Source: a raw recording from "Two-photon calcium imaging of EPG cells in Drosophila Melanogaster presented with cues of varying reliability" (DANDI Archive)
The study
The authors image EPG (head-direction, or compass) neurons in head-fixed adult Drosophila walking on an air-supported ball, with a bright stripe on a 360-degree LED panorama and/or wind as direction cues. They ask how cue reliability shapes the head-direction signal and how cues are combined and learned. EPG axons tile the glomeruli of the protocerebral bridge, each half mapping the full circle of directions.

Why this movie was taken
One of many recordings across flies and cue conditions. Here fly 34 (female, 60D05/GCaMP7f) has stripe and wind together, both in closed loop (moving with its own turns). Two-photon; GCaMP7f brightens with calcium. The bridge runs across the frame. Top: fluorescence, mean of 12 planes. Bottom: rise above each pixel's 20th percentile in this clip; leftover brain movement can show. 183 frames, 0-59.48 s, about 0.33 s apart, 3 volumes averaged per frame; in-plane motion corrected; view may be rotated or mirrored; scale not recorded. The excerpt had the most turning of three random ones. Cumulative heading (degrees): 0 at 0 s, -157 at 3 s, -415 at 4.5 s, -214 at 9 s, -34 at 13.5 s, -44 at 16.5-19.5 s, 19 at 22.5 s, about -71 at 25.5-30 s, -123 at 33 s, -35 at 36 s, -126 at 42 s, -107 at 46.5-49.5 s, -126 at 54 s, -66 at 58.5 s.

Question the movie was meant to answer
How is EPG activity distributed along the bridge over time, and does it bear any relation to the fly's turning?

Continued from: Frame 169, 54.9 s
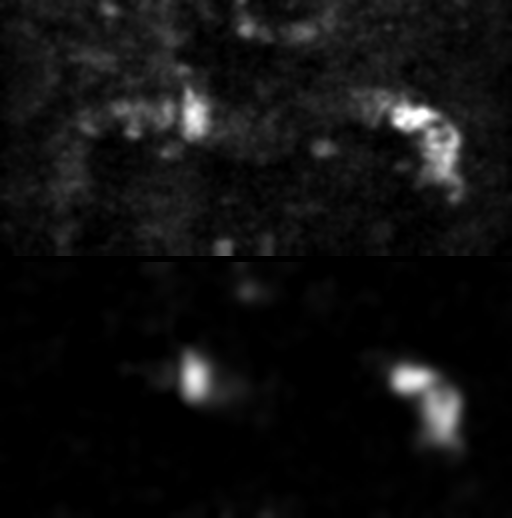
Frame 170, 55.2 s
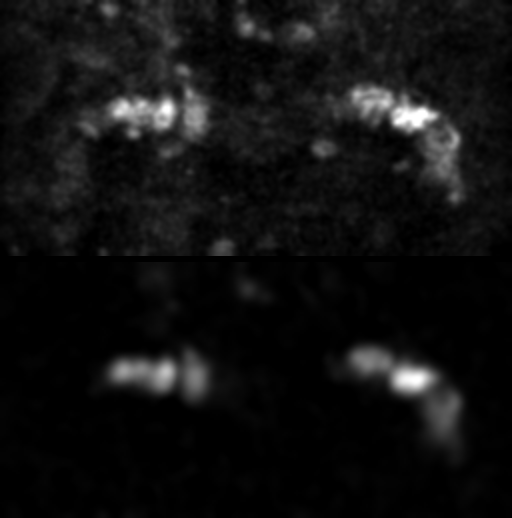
The compass bump steps quickly in the positive direction, by about one glomerulus within a single 0.33 s frame. In the first half, nearly silent middle EPGs switch on strongly as the near-midline glomerulus loses much of its signal. In the second half, the middle group joins in and the outermost EPGs fade, while the inner of the two outward groups stays brightest. Because activity is gained on one flank and lost on the other in both copies, this is ring rotation rather than simple broadening.

The direction fits the heading's rise from -126° at 54 s to -66° at 55.5 s, and supports the suggestion that a reversal was starting. Spread evenly, that turn would cover only about 13° here, against about 45° for the bump, so the fly probably makes much of it as a quick turn, with PENs pushing the bump, although a catch-up by a lagging bump is possible. The bump's present width probably combines movement averaged within the frame with GCaMP7f decay in the EPGs left behind.

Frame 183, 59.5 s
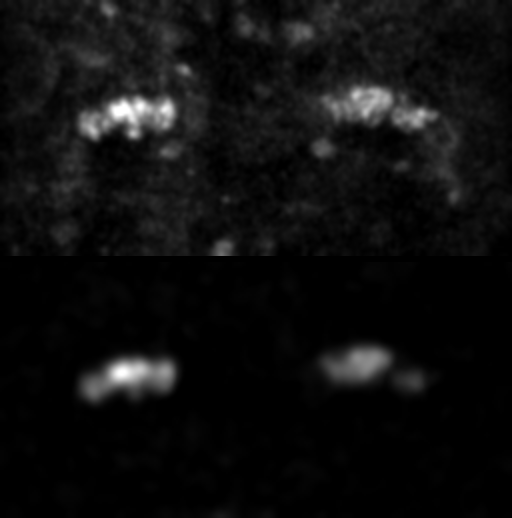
The compass bump completes its positive-direction shift, fast while the fly turns and then as a slow creep without turning, and settles. By 55.9 s the first half's near-midline glomerulus and the second half's outermost EPGs are almost silent, supporting the idea that part of the earlier width was signal left behind. Heading reaches -66° at 55.5 s, so the fast part tracks the turn. From then to about 58.2 s activity edges on in both copies: the first half recruits EPGs outward of its middle group, while the second half's outward group dims and neighbours toward the midline join in. Both then nearly hold to the end.

Heading stays between -66° and -68° to 58.5 s, so the creep, somewhat less than one glomerulus, is probably drift, and the bump weakens slowly as it did in the earlier still periods. It ends close to its place around 25-30 s, when heading was about -71°. The heading map thus seems to survive a full lap, several reversals and the probable drift near 48 s, with stripe and wind input probably restoring it. The second half again dims as its bump moves toward the midline, fitting glomerulus-dependent brightness on top of the overall decline. Over the minute, bump position mostly follows heading, but strays when the fly stops turning.

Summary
EPG neurons encode heading as one activity bump on the ellipsoid-body ring, which their axons copy into each half of the protocerebral bridge. Known circuitry keeps the bump alive through recurrent excitation and Δ7-mediated inhibition, PEN neurons shift it during turns, and ring neurons anchor it to stripe and wind; only EPG calcium is visible here. Both copies moved together throughout. From 0.3 to 5.9 s the bump made slightly more than one lap during negative turning, leaving one end of each map and re-entering at the other (3.6-4.2 s), and trailing the fastest turn by up to about two glomeruli. From 6.5 to 14.1 s it retraced this path in steps during positive turning. Quick shifts and reversals followed at 14-16, 22-24, 32-36 and 37-42 s, separated by holds. In the holds the bump weakened and slid: slightly at 18-20, 28-32 and 56-59 s, and by about two glomeruli at 46.4-49 s, after which it recovered by 52.9 s. It ended at 59.5 s close to its place around 25-30 s.

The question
The movie largely answers this. EPG activity forms one bump per half, usually two to three and a half glomeruli wide, at matching places in two maps read in the same direction. Bump position follows heading closely: read every 1.5 s, the two correlate at about 0.92 with a gain near one and a delay of a few tenths of a second. Bump direction reverses with turn direction, one lap accompanies about 360° of turning, and even short swings are matched, as at 14-16 s (-34°, -75°, -44°) and 36-40.5 s (-35°, -96°, -29°, -97°). The main mismatches come when heading is constant, above all at 46.4-49 s, and the 32 s jump was larger than the turn, probably because it undid earlier drift. Only the peak at 39.9 s goes beyond the listed heading without a reading to check it. One recording cannot separate self-motion, stripe and wind.

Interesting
1. The bump comes loose when the fly stops turning, even with both cues present. Near 47-48 s it dimmed, widened and moved about 100° while heading read -107° three times, then returned by 52.9 s. Smaller slides accompanied the other still periods. Confidence is fairly high that this is drift, lower about its cause. Test: compare full-rate heading with bump position and strength, then repeat with cues removed or ring neurons silenced.

2. Turning sets bump strength. Over 1.5 s steps, bump strength rises with the amount of turning (rank correlation about 0.8), falling by half over 24-30 s and recovering when the fly turns at 32 s. The same fly with the stripe alone, and two other flies, show the same relation (0.6-0.85). PEN drive may contribute; other work finds that dopamine neurons active during turns account for much of such a relation (PMC9729112). Confidence in the pattern is high, in its cause moderate, because forward speed is not given. Test: regress strength on forward and turning speed, and silence PENs or the dopamine neurons separately.

3. Brightness depends on which glomeruli are active. The inner glomeruli of both halves reach only about half the calcium rise of the rest, so each copy dims as its bump passes near the midline (second half at 7-9, 22.6 and 39.9 s; first half at 3.6, 10.8 and 34.0 s). Their resting fluorescence is also lower, so expression or depth is the likelier cause, with unequal EPG excitability possible. Test: normalise each glomerulus with a co-expressed calcium-insensitive reporter and compare flies.

